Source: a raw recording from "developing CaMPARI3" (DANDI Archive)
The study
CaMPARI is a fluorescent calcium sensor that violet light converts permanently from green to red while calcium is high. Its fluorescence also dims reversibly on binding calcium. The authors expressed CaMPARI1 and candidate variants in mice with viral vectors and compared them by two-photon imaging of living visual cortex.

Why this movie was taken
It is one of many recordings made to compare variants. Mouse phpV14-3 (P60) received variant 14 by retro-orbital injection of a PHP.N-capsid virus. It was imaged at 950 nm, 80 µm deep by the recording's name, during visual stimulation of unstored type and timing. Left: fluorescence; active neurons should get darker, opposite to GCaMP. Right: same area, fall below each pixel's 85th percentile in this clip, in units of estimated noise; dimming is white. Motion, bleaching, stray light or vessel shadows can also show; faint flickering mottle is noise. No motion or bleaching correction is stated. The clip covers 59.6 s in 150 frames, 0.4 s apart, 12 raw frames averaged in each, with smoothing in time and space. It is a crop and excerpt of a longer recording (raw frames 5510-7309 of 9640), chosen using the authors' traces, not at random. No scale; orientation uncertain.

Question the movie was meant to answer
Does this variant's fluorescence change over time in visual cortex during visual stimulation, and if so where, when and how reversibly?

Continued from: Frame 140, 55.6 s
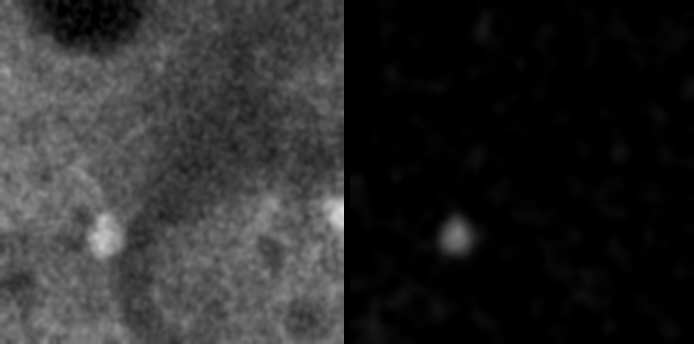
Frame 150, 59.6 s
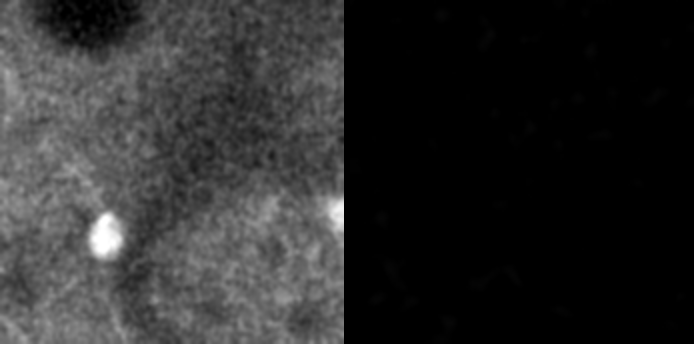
The bright neuron finishes clearing its third large probable calcium load and returns to rest. Its deficit falls without pause, is slight by 57.2 s and practically gone by 57.6–58.0 s, about six seconds after the peak and sooner than after the second event. The soma keeps brightening to about 59.2 s, reaching the top of the display. Pumps and exchangers have probably restored low calcium, leaving most of the sensor in its bright state. The neuropil and edge cell had recovered before it.

The dendrite-like process stays attached to the tapered end as the soma recovers, so focus loss and return cannot easily explain the whole recovery. Its changing shape, and a thin process appearing below the soma by 58.4 s, still suggest small plane shifts.

Variant 14 therefore reports three large, reversible dips in one neuron, with no lasting loss across the minute. Each rode on a broader dip in which the edge cell lost about a fifth of its brightness and the neuropil about a tenth, recovering sooner. Similar broad dips near 38 and 46 s came without a large dip in this soma. Shared activity or axial movement could cause the broad part. Without stimulus times, I cannot call any of it visually driven.

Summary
Neurons in living visual cortex carry variant 14, whose calmodulin binds calcium and reversibly dims the fluorescence. Firing should darken a cell; pumps and exchangers should then restore it. One bright neuron, possibly in layer 1 or upper layer 2, shows the deepest changes. After weak dips near 0.8 and 7.6 s, its soma darkened from 12.8 s to a minimum at 14.8 s (about 35%) and regained about 70% of the loss by 18.8 s. A second large dip peaked at 24.0 s; recovery was interrupted by a smaller dip at 27.6 s and was complete by about 35.6 s. A third peaked at 51.6 s and was practically gone by 57.6–58.0 s. These dips probably report bouts of firing, although spikes were not recorded. Each large dip rode on a broader one: the edge cell lost about 19–24% and the neuropil about 8–11%, reaching their minima 0.4–0.8 s earlier and recovering sooner. Broad dips near 38 and 46 s came without a large dip in this soma.

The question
Partly answered. Variant 14's fluorescence clearly changes: one soma loses about a third of its brightness around 14.4–15.2, 23.6–24.0 and 51.2–52.0 s, and recovers over roughly six seconds to more than ten. The edge cell and neuropil change too, by less and more briefly. The 26.0 s frame shows the neuron's specificity best: neuropil is back at its bright level while the soma is still about 22% down. This argues against bleaching or light loss, and sideways movement is negligible. Calcium is the likeliest cause of the soma's long component. The shared component is unsettled: the fainter possible cell barely dims in the first two large events, which speaks against uniform light loss, but thin processes vanish during the dips, so axial movement remains possible. Without stimulus times, the movie cannot show visual drive, and a selected excerpt cannot characterise or rank the variant.

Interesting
1. The soma darkens within one to two seconds but recovers over several, at different rates after each event. Different firing durations, slow calcium clearance or slow sensor release could explain this; slow calcium unbinding is known for the parent CaMPARI1 (PMC6202339). I am confident of the asymmetry, not its cause. Simultaneous electrical recording, plus calcium-step measurements on purified sensor, would separate them.

2. The broad dips may be network activity: in layer 2/3 of mouse visual cortex, neuropil responds to moving gratings more reliably than neighbouring somata (PMC5519560). Many are spaced about 7–10 s apart, not unlike the 8 or 12 s grating cycles of a related CaMPARI recording protocol (PMC9871923), but the spacing is irregular and the stimulus here is unknown. My confidence is low. Logged stimuli, volumetric imaging and a calcium-insensitive reference would separate activity from axial movement.

3. A deficit at the soma's tapered end fades while the soma stays dim in all three large events. A thin dendrite could clear calcium sooner, but the deficit follows the neuropil's timing, so I do not assign it to this cell.

